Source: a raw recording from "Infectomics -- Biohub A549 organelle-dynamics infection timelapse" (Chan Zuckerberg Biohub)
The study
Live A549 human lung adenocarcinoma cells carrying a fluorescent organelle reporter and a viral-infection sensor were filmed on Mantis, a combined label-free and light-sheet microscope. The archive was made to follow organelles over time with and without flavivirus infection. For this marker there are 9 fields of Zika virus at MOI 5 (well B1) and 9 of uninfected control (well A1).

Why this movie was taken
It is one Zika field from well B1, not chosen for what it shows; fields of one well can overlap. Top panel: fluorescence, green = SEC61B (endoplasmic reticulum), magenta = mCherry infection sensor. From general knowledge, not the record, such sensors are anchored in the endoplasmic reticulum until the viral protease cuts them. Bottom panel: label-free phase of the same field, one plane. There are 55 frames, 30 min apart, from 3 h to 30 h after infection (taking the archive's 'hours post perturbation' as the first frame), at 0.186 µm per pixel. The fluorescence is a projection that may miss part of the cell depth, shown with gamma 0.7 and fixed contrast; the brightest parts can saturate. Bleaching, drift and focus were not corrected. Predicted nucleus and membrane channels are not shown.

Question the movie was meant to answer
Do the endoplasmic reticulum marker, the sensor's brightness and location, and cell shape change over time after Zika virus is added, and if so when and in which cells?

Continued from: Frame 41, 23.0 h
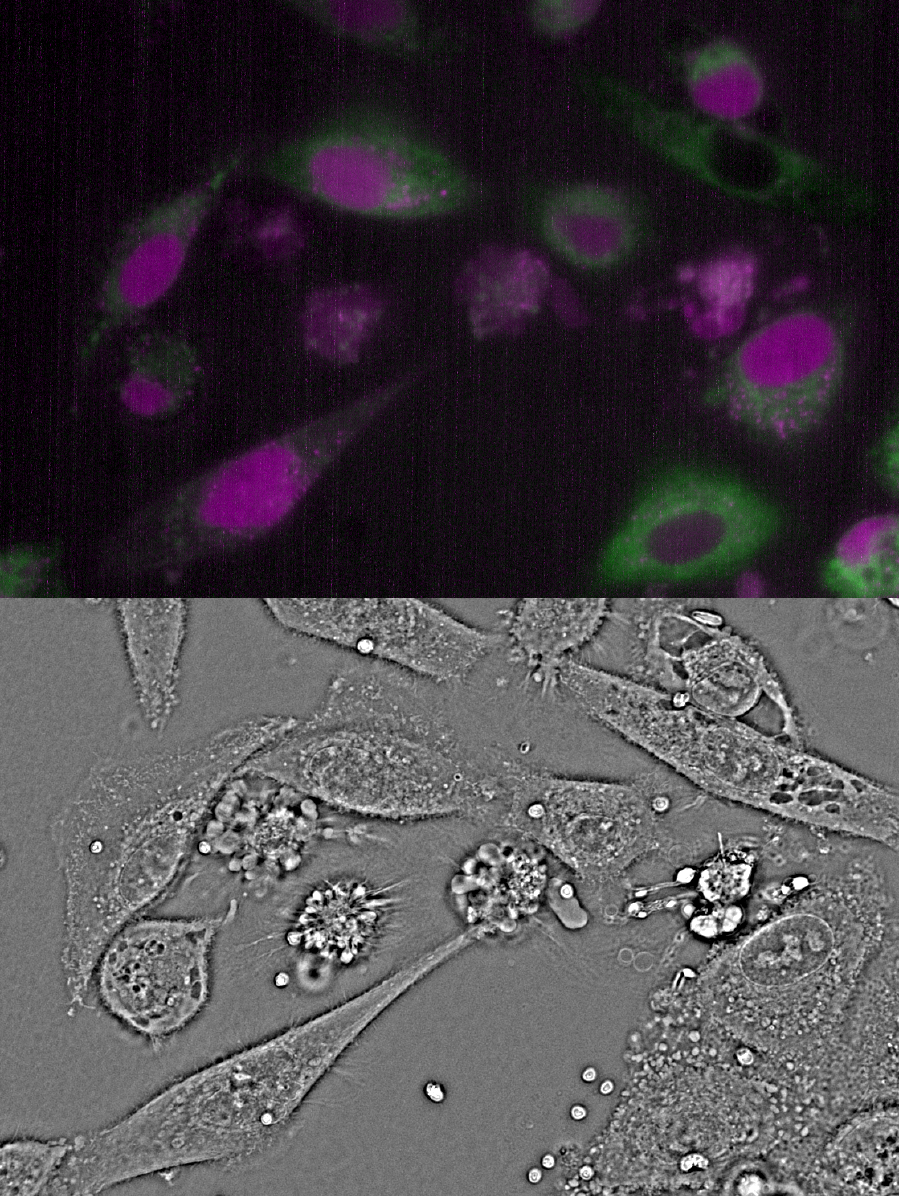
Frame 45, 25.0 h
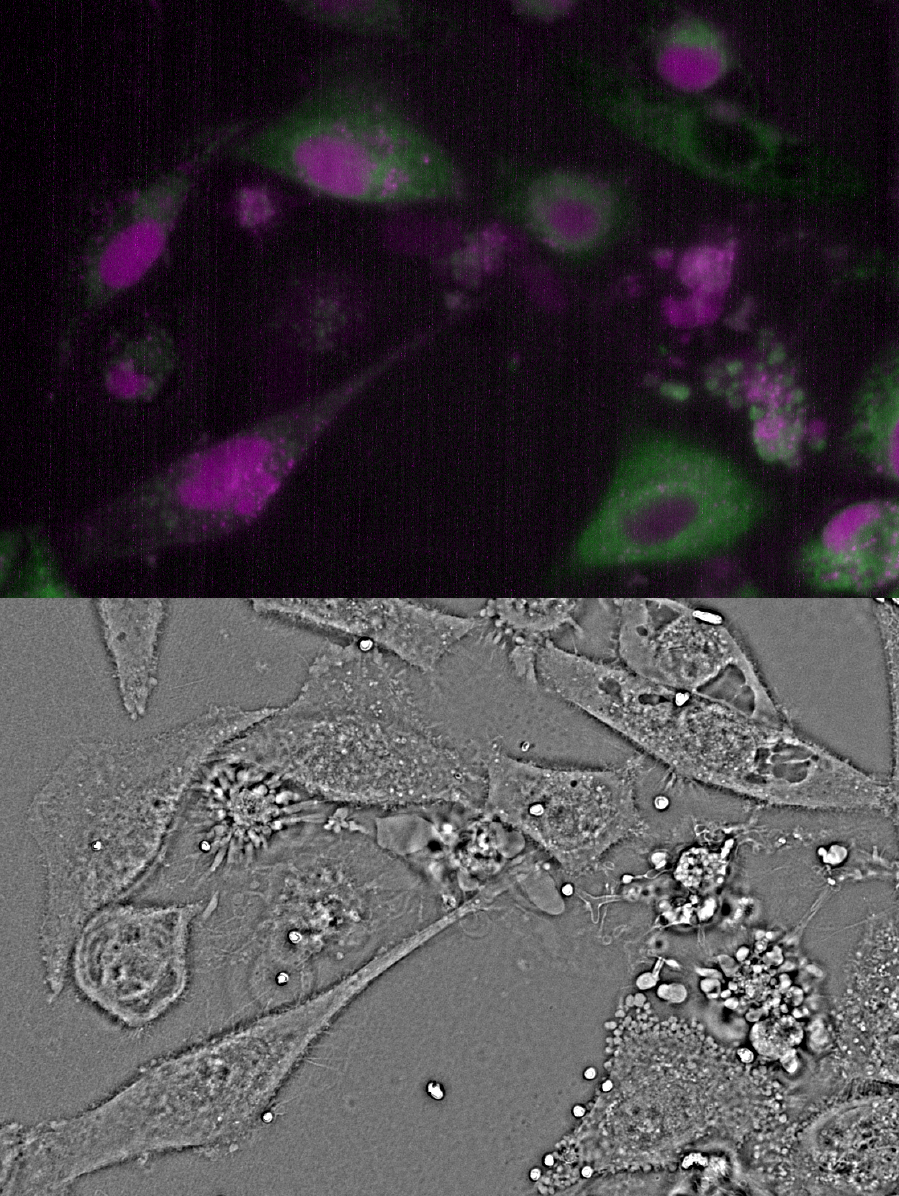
The surviving paired weak-SEC61B cell now dies, probably by apoptosis. It is still spread at 24 h with a large, smooth mCherry-filled nucleus, but by 24.5 h it has collapsed into blebs around a shrunken, two-lobed mCherry body, probably the condensing nucleus. By 25 h that body has lost its uniform fill and mCherry is scattered among SEC61B-bearing blebs, as nuclear breakup and escape of soluble sensor would produce. Both partners were strong candidates for protease cutting and both died, which is suggestive, but they died over 6 h apart and the similarly bright elongated cell survives.

The oval cell's corpse is losing integrity: its mCherry spreads diffusely around 24 h and fades, leaving a flat, low-contrast ghost, consistent with secondary membrane rupture. The central corpse's blisters also enlarge.

The spindle-shaped cell keeps its clear compartments and gains more at its other end, yet stays spread, so vacuolation has not led to death there. Its sensor is too weak to tell whether the protease is involved.

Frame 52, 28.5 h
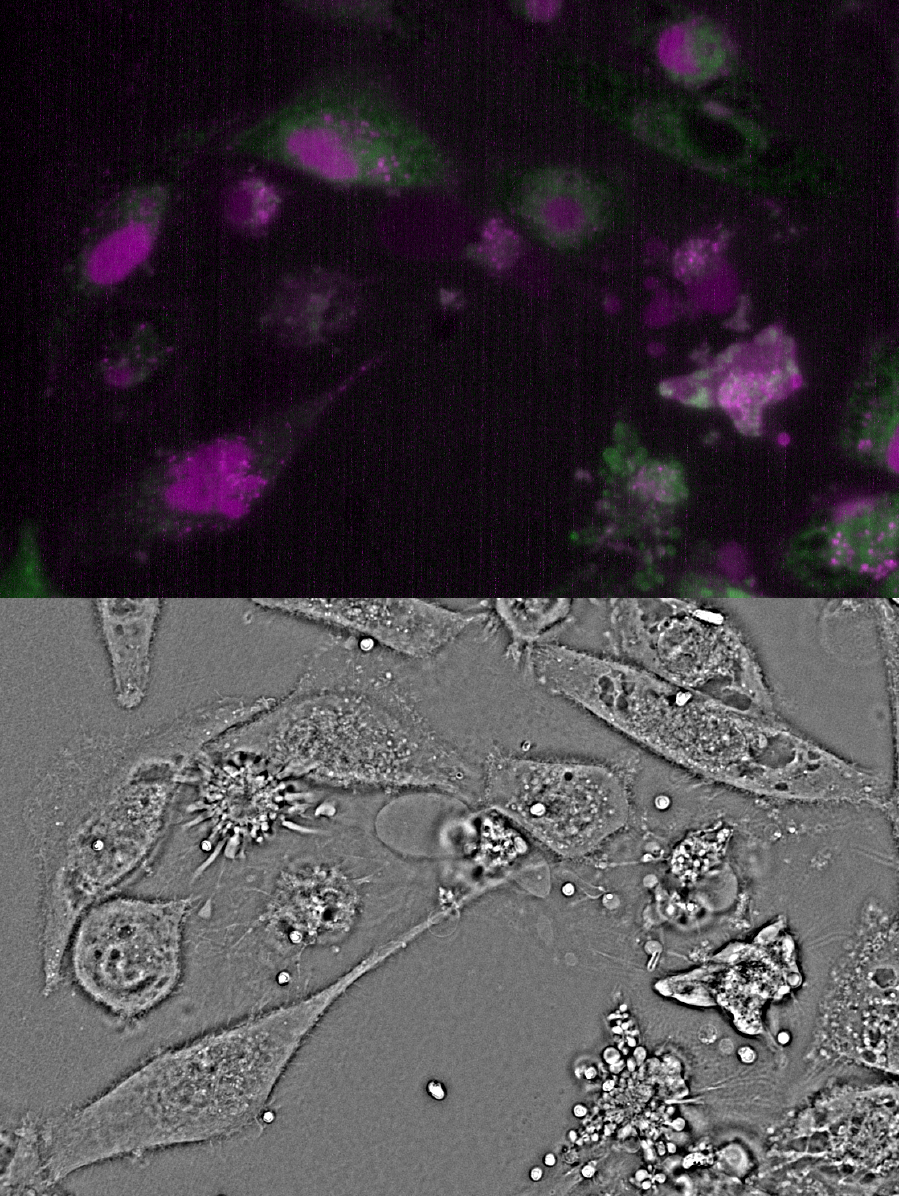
The bright-SEC61B cell below the dying paired cell now dies too, probably by apoptosis. It is still spread at 25.5 h, but by 26 h it has contracted into ER-filled blebs around a nucleus with its ER rim intact. By 27 h it has broken into separate SEC61B-bearing bodies and no uniform nucleus remains. Small refractile beads lined its border at 25 h, but they had done so for many hours and also line healthy uninfected cells, so they did not announce its death. Its nuclear mCherry stayed dim, so a strong sensor signal is not needed before death, while the elongated cell keeps a bright nucleus and survives.

The other paired cell's corpse draws its blebs into a dense, angular remnant by 28.5 h, probably through collapse and loss of water.

In the upper-right cell, SEC61B gathers into a compact mass that presses the mCherry-filled nucleus into a crescent. Together with its large nuclear sensor gain, this is the best candidate for viral ER remodelling, although stress-induced ER crowding could look similar. The upper outer-margin cell narrows and thickens but remains intact, with its nuclear mCherry still climbing to 26.5 h.

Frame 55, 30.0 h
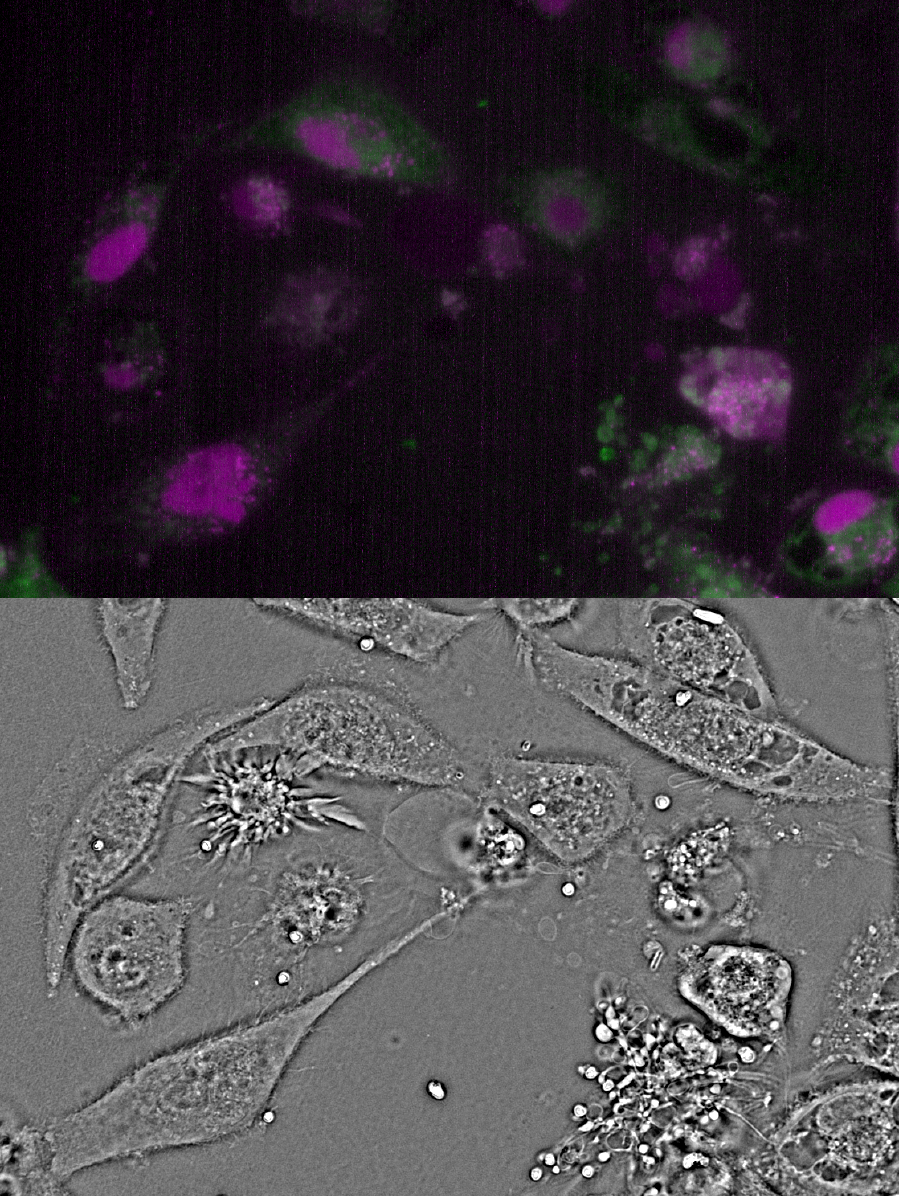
The second paired cell's corpse changes shape: its angular remnant retracts its points from 29 h and becomes a rounded body by 29.5 h, with diffuse mCherry filling its edges. Water entry through a failing membrane could round it, but its area does not clearly grow, so swelling is unproven. The bright-SEC61B cell's corpse keeps dispersing into SEC61B-bearing bodies, with beaded strands, as late apoptotic fragmentation would produce.

The vacuolated cell at the lower right edge again exposes a bright, smooth mCherry-filled nucleus by 29.5 h, pushed aside by ER and sensor puncta. That nucleus was already bright up to about 25.5 h and had been covered since, so this is nuclear movement rather than new sensor release. SEC61B borders its dark compartments, better support for ER-derived vacuoles than before, although ER squeezed between other vacuoles would look similar.

The spindle-shaped cell retains compartments, and the elongated cell survives with a bright nucleus. Sensor relocation, vacuolation and death thus remain loosely coupled from cell to cell. Uninfected fields show neither such nuclear filling nor lasting bleb-covered corpses by this time, so infection is the likely cause of both here, without proof for any single cell.

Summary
The ER, marked by SEC61B, is where Zika makes and cuts its polyprotein. The sensor should release mCherry from that membrane once the viral protease acts. From 3 to about 8 h the cells migrated, kept a reticular ER and moved sensor-bearing vesicles back and forth. Nuclear mCherry then rose cell by cell: in the upper paired cell from about 8 to 9.5 h, doubling by 11.5 h; in the lower paired and elongated cells from about 12.5 h; and in both outer-margin cells by 12.5 h, the upper one climbing to 26.5 h. It stayed low in the weak-SEC61B cell beside them and nearly so in the bright-SEC61B cell below the pair. One cell divided at 10 to 11 h; one daughter, the upper-right cell, kept dense SEC61B beside its nucleus from then on, gained nuclear mCherry and formed large clear compartments from 17.5 h. The spindle-shaped cell formed them by 22 h. Six cells contracted into blebs, probably by apoptosis: at 11.5 h, two by 18 h, then at 22.5, 24.5 and 26 h. Some corpses later swelled or dispersed.

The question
Largely answered for the sensor, partly for the rest. Sensor relocation is clearest: nuclear mCherry about doubles in the paired and elongated cells and rises severalfold in the upper outer-margin cell, whereas nuclei in three uninfected fields do not fill this way; a second Zika field does. A related reporter begins to relocate about 8 h after dengue infection (PMC9640912). The central cell's nucleus looked richer in mCherry by 10.5 h mainly because SEC61B dimmed; its nuclear level was almost flat. SEC61B dims overall, but by about half in uninfected fields by 16 to 18 h too, so bleaching or imaging shifts explain much of it. ER compaction is convincing mainly in the upper-right cell, where it began at mitotic exit and so is not cleanly viral. Lasting bleb-covered corpses were seen only with virus. Nuclear mCherry predicts death poorly: two cells with little died, and the elongated cell survives to 30 h with much. Each condition is one well, and viral antigen was not stained.

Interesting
1. The compact cell's nucleus repeatedly lobes and smooths between 5 and 10.5 h. Shifting cytoskeletal load on a soft lamina could do this; changing optical level may exaggerate it. Lobed nuclei also occur in uninfected fields, so infection is not needed. Moderately sure. Z-stacks with a lamin marker, with and without myosin inhibition, would test it.

2. The spindle-shaped cell forms clear compartments from 22 h, but it carries almost no sensor from the start, so its dark nucleus cannot show that vacuolation is independent of the protease. Other vacuolated cells, at the upper right and lower right, do have mCherry-filled nuclei, and thin SEC61B rims border some compartments, as expected for the ER-derived vacuoles reported with Zika (PMC6971992). The vacuoles are certain, their cause is not. Staining for viral NS3 and for ER and endosomal membranes would separate these.

3. The central corpse grows smooth blisters from about 23 h that carry faint mCherry but no visible SEC61B. Soluble sensor probably fills membrane swollen by water entry after uncleared apoptosis. Fairly sure of the swelling, less of the route. Annexin V, a caspase reporter and a membrane-impermeant dye would order caspase activation, swelling and rupture; caspase inhibition would test dependence.

